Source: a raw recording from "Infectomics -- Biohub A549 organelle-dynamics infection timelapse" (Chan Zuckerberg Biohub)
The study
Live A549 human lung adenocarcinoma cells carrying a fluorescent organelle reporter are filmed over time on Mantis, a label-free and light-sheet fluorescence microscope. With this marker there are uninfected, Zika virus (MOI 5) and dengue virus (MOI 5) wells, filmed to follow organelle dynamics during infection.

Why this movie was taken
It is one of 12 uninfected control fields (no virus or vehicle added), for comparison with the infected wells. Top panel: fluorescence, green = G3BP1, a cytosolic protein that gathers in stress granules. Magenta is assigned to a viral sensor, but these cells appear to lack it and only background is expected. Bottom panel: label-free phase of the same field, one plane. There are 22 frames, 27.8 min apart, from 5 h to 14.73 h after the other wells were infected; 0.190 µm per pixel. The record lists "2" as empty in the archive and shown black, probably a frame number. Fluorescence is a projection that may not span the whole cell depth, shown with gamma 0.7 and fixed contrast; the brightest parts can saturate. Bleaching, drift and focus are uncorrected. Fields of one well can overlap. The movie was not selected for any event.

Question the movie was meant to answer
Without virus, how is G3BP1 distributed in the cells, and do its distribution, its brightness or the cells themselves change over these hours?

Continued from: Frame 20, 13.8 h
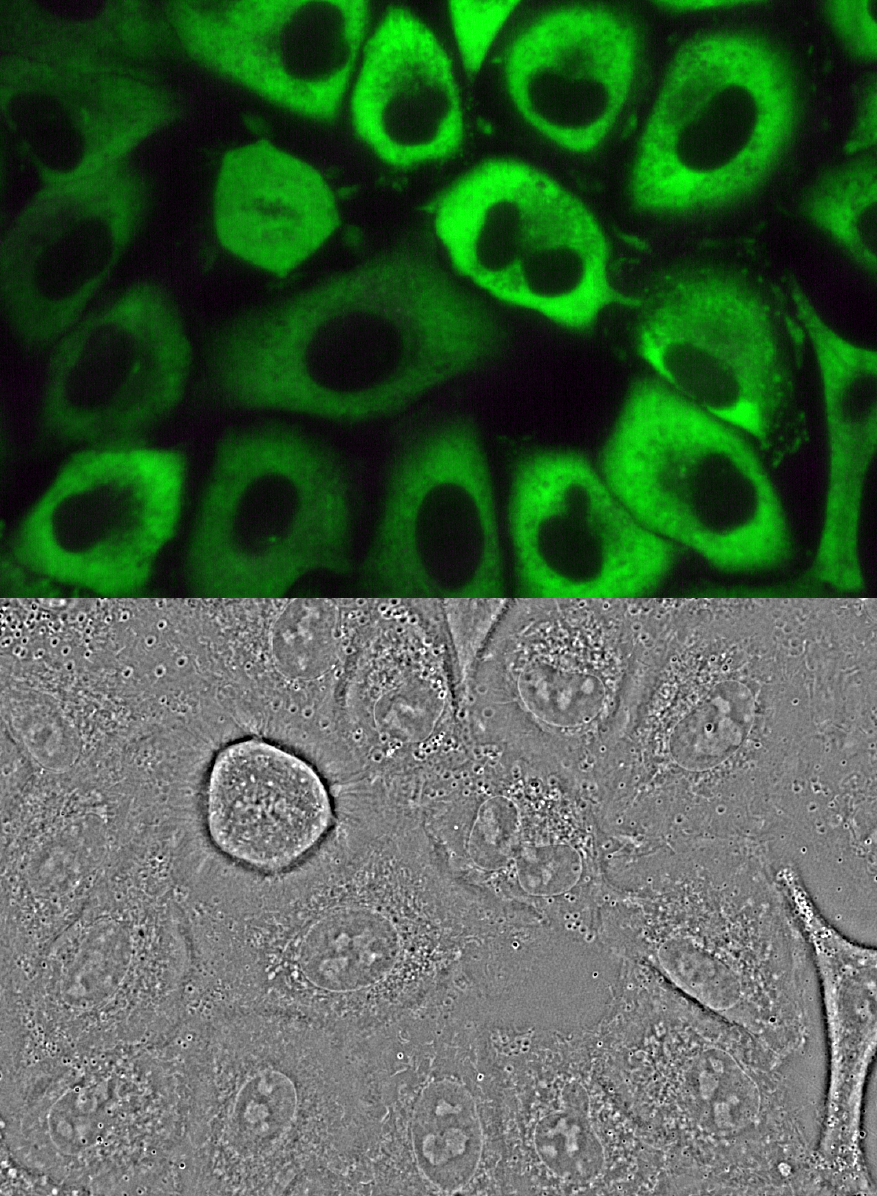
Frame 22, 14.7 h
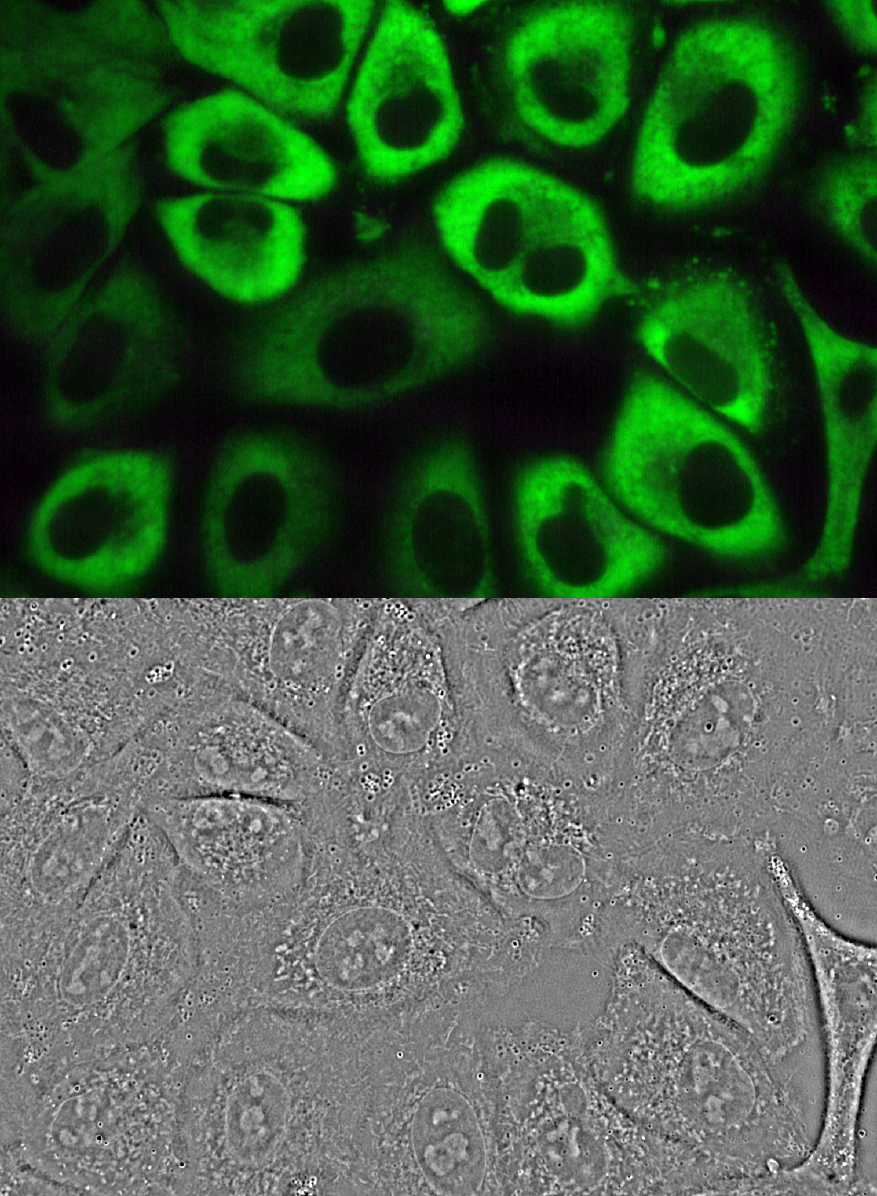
The binucleate cell has completed a two-way division, turning two nuclei in one cytoplasm into one nuclear mass per daughter. By 14.3 h a cleft separated two ragged, spreading daughters whose small, lumpy nuclei beside it already excluded G3BP1, so envelopes were probably re-forming. A hazier, half-excluded zone behind each nucleus is probably organelle-rich cytoplasm. By 14.7 h both daughters had smoother outlines, flatter phase borders, visible nucleoli and an enlarged, strongly G3BP1-free nucleus, crescent-shaped in one and deeply two-lobed in the other. The chromosome sets probably shared a bipolar spindle, with extra centrosomes clustered if present; the feared multipolar split did not occur. Each daughter probably inherits a higher chromosome number. Their brighter cytoplasm fits renewed nuclear exclusion plus a focus change, and a small G3BP1-containing cytoplasmic fragment remains outside.

The wedge at the top, re-extended by 13.8 h, has withdrawn again, showing repeated probing. Dim cells fade and lose their thin margins together while phase still shows them spread, so a higher fluorescence plane is likelier than reporter loss. Through the final frame, these cycling controls show no clear stress-granule response.

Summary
These A549 cells kept G3BP1 soluble in the cytoplasm and out of interphase nuclei, as expected when few ribosome-free mRNAs are available to draw it into stress granules. Around this steady state, the cells kept dividing and reshaping. A mononucleate cell on the left had lost nuclear exclusion and formed a chromosome plate by 6.9 h, had split into two daughters by 7.3 h, and had respread with smooth, oval nuclei by 12.9 h. A cell at the left edge probably divided around 10.6–11.0 h, with a likely sister just entering view, although its cleavage was not caught. The large binucleate cell lost both nuclear boundaries by 13.3 h, was compact at 13.8 h, and had cleaved by 14.3 h into two cells. Their nuclei, one crescent-shaped and one deeply two-lobed, were strongly G3BP1-free by 14.7 h. Entry of G3BP1 into the nuclear space and its later exclusion thus reported envelope breakdown and re-formation. Interphase cells meanwhile moved cytoplasm in and out of thin lamellae, ruffled their edges and repeatedly extended and withdrew a probing wedge, while a bare patch stayed open.

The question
Partly answered. Distribution is clear: G3BP1 is diffuse and cytoplasmic at 5.0, 7.3, 10.1, 12.9 and 14.7 h, with no stress-granule wave. The exceptions are mitotic mixing, single juxtanuclear spots and specks in one cell. The cells themselves clearly change, through divisions (6.9–7.3 h and 13.3–14.7 h) and edge remodelling. Brightness also changes, but probably not for a cellular reason. The brightest tenth of the field lost just over a quarter of its intensity between 5.0 and 12.4 h and regained a little afterwards; dim cells dipped at 12.4 and 14.7 h. A second field of this well followed nearly the same course, including those dips, so shared optics, focus or bleaching is likelier than reporter turnover, though these cannot be separated here. In a dengue well of the same experiment, one reporter cell showed about a dozen compact round granules at 12.9 h, so granules are readily seen with this imaging when they form. Whether these uninfected cells would form them under stress is untested, and one field cannot represent the well.

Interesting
1. The binucleate cell lost both nuclear boundaries together and divided in two, with one nuclear mass per daughter (12.9–14.7 h). Its two nuclei probably merged their chromosomes on one bipolar spindle, perhaps with clustered centrosomes. The two-way outcome is certain; spindle and ploidy are inferred. Labelled histone, tubulin and centrin, with DNA content measured in the daughters, would test this.

2. The domed cell gained peripheral G3BP1-containing specks from about 10 h, a group its neighbours lacked. Most late specks lie over its thin lamella and, at 14.3–14.7 h, coincide with compact bodies in phase more than chance allows. This favours vesicles, local thickenings or small assemblies inside the cell over shed remnants, although ragged pieces at the outermost edge may be ruffles. They are weaker than the granules in the dengue well. A lysosome or membrane dye, G3BP1 with a second granule marker, and cycloheximide, which should dissolve true stress granules, would separate these.

3. Small juxtanuclear spots recurred in several cells. The one between the central cell's nuclei lasted from 5.0 to about 12.4 h and was then lost. They may mark a centrosomal or Golgi-associated body, or autofluorescence. Their presence is fairly sure, their identity is not. Pericentrin, Golgi and lysosome markers, reporter-free cells and faster z-stacks would decide.

